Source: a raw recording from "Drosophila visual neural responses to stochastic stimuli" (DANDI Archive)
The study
The authors altered ion channel expression in single cell types of the fly's motion-detection circuit to ask how the timing of excitatory and inhibitory inputs sets the speed tuning of the direction-selective T4 and T5 cells. Tm3 neurons of the medulla excite T4.

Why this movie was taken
It is one of many recordings collected to measure cell responses to visual stimuli, with and without manipulation; it was not chosen for what it shows. A living female Drosophila carries RNAi against the potassium channel slowpoke in Tm3 (Tm3_ArcLD_SloRNAi); other files are unmanipulated controls. One panel: two-photon fluorescence (930 nm) of Tm3 neurons in the optic lobe with the voltage indicator ArcLight, which dims slightly on depolarisation. Clip 0 to 59.69 s, 195 frames, each averaging 4 raw frames (1-780 of 10060), about 0.31 s apart if the stated 13 Hz is right (the series header says 3 Hz). The stimulus shown is not stored; scale unknown. Frames appear already motion-corrected, which can leave black margins and jumps; 61 strongly shifted raw frames were moved back. Smoothed, fixed contrast, enlarged 2x; bleaching uncorrected. Averaging hides fast signals, and voltage changes may be too small to see. Horizontal stripes or uniform flicker are probably stray stimulus light.

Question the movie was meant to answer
How does the voltage of Tm3 neurons with slowpoke RNAi change over time during visual stimulation?

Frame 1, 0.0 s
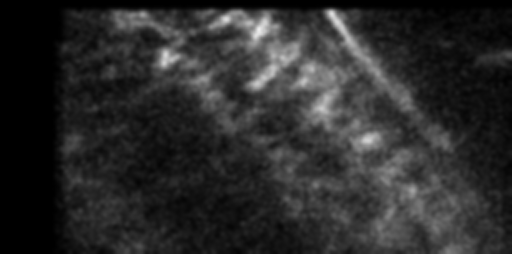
The Tm3 neurons carry ArcLight in their membranes, and their labelled processes form an irregular band with short, slanted bright segments and patches repeating along it. These are probably arbors of neighbouring columnar cells within a medulla layer, although single cells cannot be traced and the layer is uncertain. The thin, straight line beside the band could be a neurite bundle or tissue at the neuropil edge.

From other work, Tm3 belongs to the ON pathway. L1 releases glutamate that inhibits its targets, so when light increases and L1 hyperpolarises, Tm3 is released from inhibition and depolarises quickly and transiently. Its cholinergic terminals in layer 10 then excite T4 dendrites, where the timing of excitation relative to inhibition helps set speed tuning. Slowpoke encodes a calcium-activated potassium channel that helps repolarise the membrane. RNAi should weaken that brake, probably prolonging or reshaping the response, though knockdown cannot be judged here.

The experiment asks how Tm3 voltage follows light fluctuations, with depolarisation expected to dim ArcLight slightly. This frame supplies only a starting point: brightness differences between arbors mostly reflect how much indicator and membrane each contains, so they do not reveal which cells are depolarised, or whether the stimulus has begun.

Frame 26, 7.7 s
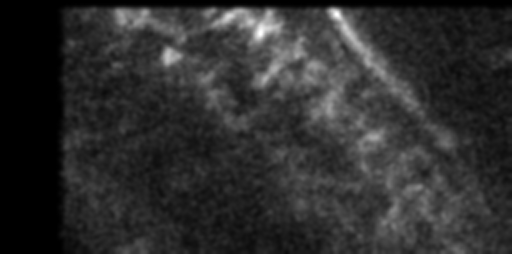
Light, probably from the visual stimulus, begins to reach the tissue at 4.0 s, and the Tm3 arbors dim together from the same moment. Until then the unlabelled surroundings are steady; afterwards they flicker and average about 40% brighter, so the fly is probably now receiving visual drive. Above that added light, the arbors lose about a fifth of their ArcLight signal by 7 s, while their arrangement stays the same.

Dimming is the direction expected when Tm3 depolarises to light, but this fall is large for ArcLight in a graded neuron and builds over seconds, whereas ON responses in other work peak within fractions of a second. The straight line at the edge fades too, by a somewhat smaller fraction. A slow shift of the brain away from the focal plane, perhaps set off when the fly reacts to the stimulus, could explain it as well, and bleaching may add to it. Sustained depolarisation is therefore possible but not shown.

The brain also moves on a faster scale: the arbors are mostly crisp until 4.0 s, smear at 4.3 s, when the edge line doubles, and then sharpen and soften by turns. The effect of slowpoke RNAi remains untested here.

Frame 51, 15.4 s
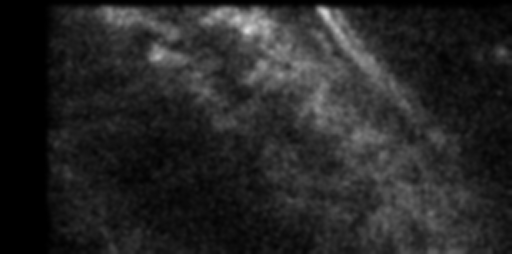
The Tm3 arbors now seem to dim and recover with the flickering light, a change of a few percent that fits voltage following the stimulus. The added light swings about every 0.8 s in this averaged record, and when it rises the arbors gain less than the unlabelled tissue around them. Above that light, ArcLight in the arbors swings by about 4% either side of its mean, more than at other rhythms. Depolarisation of an ON neuron by each light increase would do this, although averaging four raw frames may disguise the true rhythm, so no delay can be read. Movement driven by the stimulus cannot be fully excluded.

The living brain also moves. Slanted arbor segments sharpen at 8.9, 11.7 and 14.2 s and blur at 10.2, 12.9 and 15.4 s, and a faint process beside the edge line and an inverted V of fine processes farther along the band go with them. Their return in the same arrangement argues against remodelling or damage. Dark surroundings at 15.4 s reflect a low point of the flicker, so movement explains that blur.

The slower dimming deepens to nearly 30% below the level before the light, with the pattern of arbors almost unchanged. Whether slowpoke RNAi prolongs Tm3 depolarisation cannot be judged without a control.

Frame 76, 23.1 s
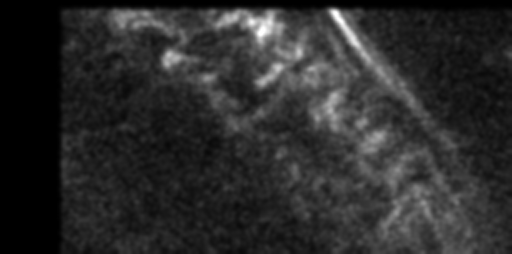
The Tm3 arbors keep the same architecture while the brain moves around them, and the light keeps flickering at the same pace. ArcLight in the arbors still tends to fall as the light rises, but by only about 2%, close to what other rhythms show over this short span. If it is a voltage signal it has weakened, as adaptation would predict; blur could also mask it.

Movement comes in brief episodes. The arbors are legible from 15.7 to 16.3 s and from 16.9 to 17.5 s, but smear at 16.6 and 17.8 s. They stay soft to 18.8 s, are crisp at 19.1, 20.6 and 23.1 s, and smear at 19.7 and 21.8 s. The slanted segments and the inverted V reappear each time in their earlier arrangement.

The edge structure broadens into two parallel strands at 16.6, 17.8 and 21.8 s, but has one dominant bright strand in the sharp frames. Either the brain occupied two positions during averaging, or it shifted to a depth where a neighbouring neurite is clearer; both point to movement.

The slow dimming has begun to reverse: by 23 s the arbors are brighter than at 15 s, which bleaching alone would not allow. Any slowpoke-dependent change in repolarisation remains unresolved.

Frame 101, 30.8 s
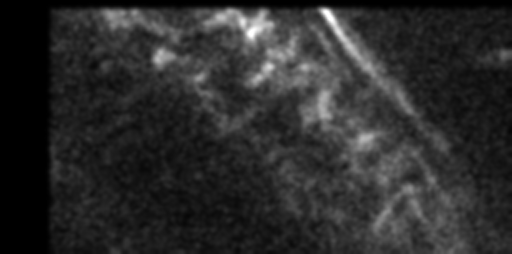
The Tm3 arbors continue to brighten slowly and to carry a small dip in ArcLight with each swing of the flickering light. The dip is about 2% either side of the mean, somewhat above other rhythms, and fits Tm3 depolarising as light increases. By 30.8 s the arbors have regained about a third of the brightness lost after the light came on. Partial recovery could mean adaptation of a sustained depolarisation, but a slow return toward the earlier focal depth is at least as likely.

Faster movement of the living brain still makes fine detail come and go. The arbors blur at 24.3 s, are crisp at 25.5 and 27.1 s, soften slightly at 28.3 s and more at 29.5 s, then sharpen by 30.8 s. Much of the sideways displacement of the whole arrangement tracks the black margin, so it mainly reflects alignment.

The brain does not return to exactly the same plane. At 30.8 s one branched mid-band arbor looks like a compact bar, and the V of thin processes on the band's inner side is fainter, while the inverted V farther along is clear. Depolarisation would not selectively reshape branches, so a slight change in depth is likelier.

A thin strand beside the edge line even in crisp frames favours a real neighbouring process for at least some of the earlier doubling. The effect of slowpoke knockdown remains unreadable.

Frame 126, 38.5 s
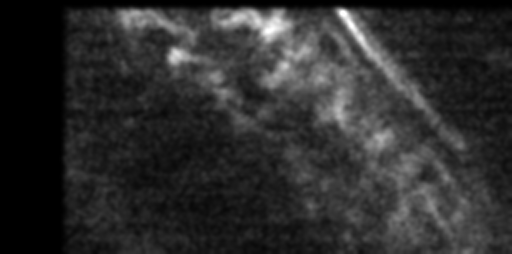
The visual stimulus probably changes near 36.5 s: the strong flicker that began at 4 s gives way to faint horizontal stripes, which would come from light changing faster than one imaging frame. Until then the Tm3 arbors still dip in ArcLight by about 2 to 3% as the light rises, as depolarisation of an ON neuron would predict, although motion noise is large over so short a span. The arbors show no abrupt step at the switch; their slow brightening simply continues.

The living brain still carries different parts of the arbors through the optical plane. They soften at 32.0 s, blur at 33.2 s, recover by 34.5 s and are sharp at 36.0 s, when a slanted segment joins a fine curved branch. They soften at 37.2 s and only partly recover by 38.5 s.

At 38.5 s the inverted V keeps one clear arm while the other is diffuse, and the inner V has lost much of one side, although the mid-band bar is distinct. This uneven recovery suggests a slight tilt or depth change; a voltage change would not erase single branches.

Stripes crossing unlabelled tissue are not Tm3's response, and if the light now changes this fast, averaging would flatten any voltage signal following it. How slowpoke RNAi alters repolarisation stays unresolved.

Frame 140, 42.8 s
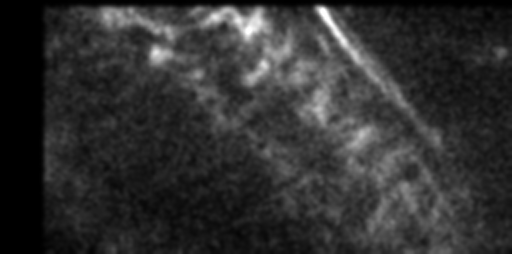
The Tm3 arbors come into clear view several times, but the living brain does not settle: crisp frames are interrupted by brief excursions. The slanted segments are sharp at 39.1 and 39.4 s, smear at 39.7 s, when the edge structure splits, and are sharp again at 40.0 s. They soften at 40.9 s, are crisp at 41.2 and 42.2 s, smear at 42.5 s and recover by 42.8 s. Loss and recovery within a third of a second point to movement rather than voltage. The inner V, half missing at 38.5 s, is complete at 40.0, 41.2 and 42.2 s but weaker at 40.6 and 42.8 s. The lost branch was therefore intact all along, which supports the tilt or depth change suggested earlier.

The faint stripes persist to 41.2 s and fade at once, about five seconds after they began, so one stimulus epoch has probably ended. Tm3's visual drive may have changed too, yet the average brightness of the arbors stays within about 2%, so no sustained voltage step appears.

A small bright spot beyond the edge structure at 42.8 s enters as alignment shifts the field; it is probably existing labelled tissue, not a newly active cell. Slowpoke's effect on repolarisation remains unreadable.

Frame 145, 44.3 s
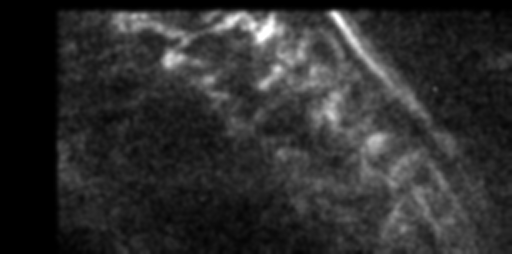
The living brain makes another abrupt excursion, and the Tm3 arbors settle into a slightly different view without a separable voltage response. From 42.8 to 43.4 s their branches stay distinct. By 43.7 s the slanted segments have smeared into a diffuse band and the edge structure splits into two close strands; both partly recover by 44.0 s and are crisp at 44.3 s. Such fast loss and return suggests the brain moved within the averaging window, probably because the fly made a brief movement, although a fast excursion in depth could contribute.

Recovery is not exact. At 44.3 s both arms of the inverted V are clearer, a neighbouring strand runs beside it, and the mid-band bar has become a rounder patch. The plane probably now cuts these processes at a slightly different depth or tilt. Depolarisation could dim Tm3 membrane, but would not smear branches and double the edge structure together, so slowpoke's effect remains unreadable.

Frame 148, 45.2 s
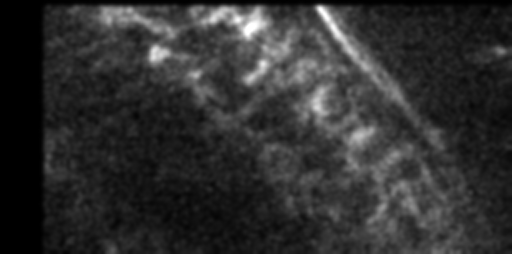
The living brain makes another brief excursion about 1.2 s after the last, and Tm3 voltage is again hidden by it. The arbors soften at 44.6 s, are smeared at 44.9 s, when the edge structure splits into separate strands, and are crisp by 45.2 s. Faint margins on both sides in the smeared frames show that differently displaced raw frames were averaged. Sideways movement therefore contributes, probably with a depth change. Similar smears at 39.7 and 42.5 s make these jerks part of a recurring movement rather than one isolated bout; its source, perhaps muscle or gut contractions, cannot be seen.

The plane again settles slightly differently. At 45.2 s the arbor nearer the slanted segment curves around a darker centre, the rounded mid-band patch is bar-like again, and the inverted V has lost its clean arms. Branches of a columnar arbor cut at a new level would look like this; Tm3 is unlikely to remodel within a second. The spot beyond the edge reappears as the field shifts, supporting existing labelled tissue. Slowpoke's effect remains unreadable.

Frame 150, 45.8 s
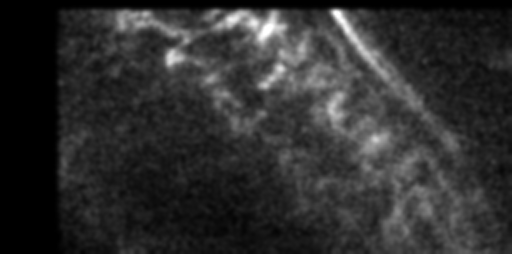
The living brain keeps drifting after the second jerk, but without the smearing of a fast movement, so the Tm3 arbors stay legible while the plane slides through them. The curved arbor becomes a straighter bar at 45.5 s and a bent segment at 45.8 s. The slanted segment softens slightly, then sharpens into a beaded process, perhaps because swellings along a neurite now lie in focus.

By 45.8 s the mid-band bar is a rounder patch again and the inverted V has partly regained its arms, much as at 44.3 s. The brain has probably moved back toward that earlier depth, which fits elastic displacement better than lasting change in the cells. The inner V, however, has lost the upper part of its long arm, so the return is incomplete.

Some parts of Tm3 sharpen while others fade, with no shared dimming or brightening. Neither depolarisation nor slowpoke's effect on repolarisation can be read.

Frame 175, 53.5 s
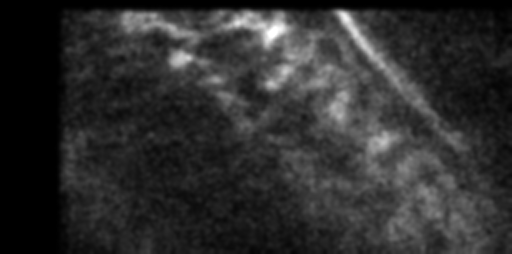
The living brain keeps moving Tm3 arbors through the optical plane, and no shared voltage step emerges. The arbors are crisp at 47.1 s, smear with a doubled edge structure at 47.7 s and stay soft at 48.3 and 48.9 s. They recover at 49.2 and 49.8 s, soften at 51.1 s, smear again at 52.6 s and regain only part of their detail by 53.5 s.

The slanted segment shows the same paired swellings at 47.1 and 49.8 s, which strengthens the idea that they are real varicosities or short side branches. At 51.1 s they fade while the curved arbor stays recognisable and a second strand strengthens beside the edge structure. Blur alone would not be so uneven, so a depth change probably contributes. By 53.5 s that arbor is a compact, lobed patch, and the inner V and inverted V are weaker: the plane has not fully returned.

Faint stripes run from 46.8 to about 51.5 s, about ten seconds after the previous set began and for a similar time, as repeated stimulus epochs would. Tm3 is probably receiving visual drive, but the arbors keep the same average brightness during the stripes and after them, within about 2%. Any response must be fast enough to average away, or too small to see, so slowpoke's effect on repolarisation remains unreadable.

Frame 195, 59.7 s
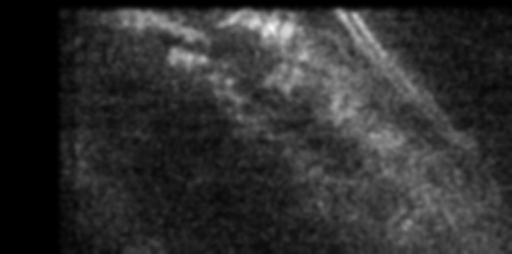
The living brain moves sharply again at the end of the clip, and the Tm3 arbors finish smeared without a separable voltage response. They sharpen by 54.5 s, when both arms of the inverted V are clear, blur at 55.7 and 56.0 s and are mostly clear from 56.6 to 58.8 s. The curved arbor and slanted segment return in nearly their earlier forms, so the incomplete view at 53.5 s was temporary.

At 59.7 s the edge structure splits into two similar strands, while the compact patch on the inner side and the brightest arbor widen sideways by a similar amount. That shared offset favours the brain occupying two positions during averaging, although a depth change may add to the loss of the inverted V.

Faint stripes return at 56.6 s, again about ten seconds after the last set began, so a stimulus probably alternates in epochs of about five seconds. The arbors show no clear step with it. Their average brightness is still about a tenth below that of the first four seconds. Across the minute the arbors repeatedly return intact, and the only sign of stimulus-driven voltage was the small dip tied to the earlier flicker. How slowpoke RNAi alters it remains unanswered; that would need faster traces aligned to the stimulus and compared with controls.

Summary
Tm3 neurons carry ON signals inward through the medulla. From other work, a light increase relieves them of L1's glutamatergic inhibition, so they depolarise and excite T4 [PMC6845231, PMC5435463]. Slowpoke channels should help end that depolarisation, and knockdown would probably prolong or reshape it.

Here, light probably from the stimulus reaches the tissue at 4.0 s and flickers until about 36.5 s. Tm3 arbors then change on two time scales. They dim together, reaching nearly 30% below their starting level by 15 s, and recover slowly to about a tenth below it by the end. On top of this they dip by a few percent with the flicker. From 36.6 s, stripes appear in epochs of about five seconds (36.6–41.2, 46.8–51.5 and from 56.6 s), with no matching step in the arbors.

The living brain moves throughout. Arbors smear for a fraction of a second and return, for example smeared at 21.8, 39.7, 42.5, 43.7 and 44.9 s and crisp at 23.1, 40.0 and 45.2 s. Single branches fade and return, so elastic displacement and focal shifts explain the changes in shape better than remodelling.

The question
Only in part. From about 6 to 36 s, ArcLight in the arbors fell as the added light rose. Above that light the swing was about 2.5% either side of the mean, roughly three times the largest at any other rhythm. It looked strongest early (about 4%) and weaker later, though short spans are noisy. This is the direction expected if Tm3 depolarises to light. It is not proof: movement locked to the stimulus is not fully excluded, the edge structure may share some of the change, and averaging may disguise the true rhythm, so delay and duration cannot be read. No response to the striped epochs was found, which fits signals too fast or small for this record. The effect of slowpoke RNAi cannot be judged: the clip has no pre-knockdown or control response to the same flicker. Motion-corrected traces at the full frame rate, aligned to the stimulus and compared with control flies, would be needed.

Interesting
1. The slow dimming starts with the light and spares the pattern of arbors, which stays almost identical. It could be sustained Tm3 depolarisation with adaptation, acidification of the cells (ArcLight contains a pH-sensitive fluorescent protein [PMC4242678]), or a slow focal shift after the fly reacts, perhaps with some bleaching. Sure of the dimming, unsure of its cause; its size makes voltage alone unlikely. Test: repeat light onset with a second, voltage-insensitive fluorophore in the same cells.

2. Tm3 labelling forms two tiers, bright patches near the edge structure and a fainter inner chain with a darker zone between (23.1, 45.2 s). These may be arbors in different medulla layers: Tm3 has dendrites in M1 and M5 and outputs in M9/10 [PMC6845231], and voltage could differ between them. Moderately sure of the tiers, unsure of the layers. Test: a depth stack with a layer marker, then separate traces for each tier.

3. The slanted segment shows paired swellings at 47.1 and 49.8 s. They could be varicosities holding synapses, or side branches cut in cross-section. Low to moderate confidence. Test: sparse Tm3 labelling with the presynaptic marker Bruchpilot, or comparison with connectome reconstructions.

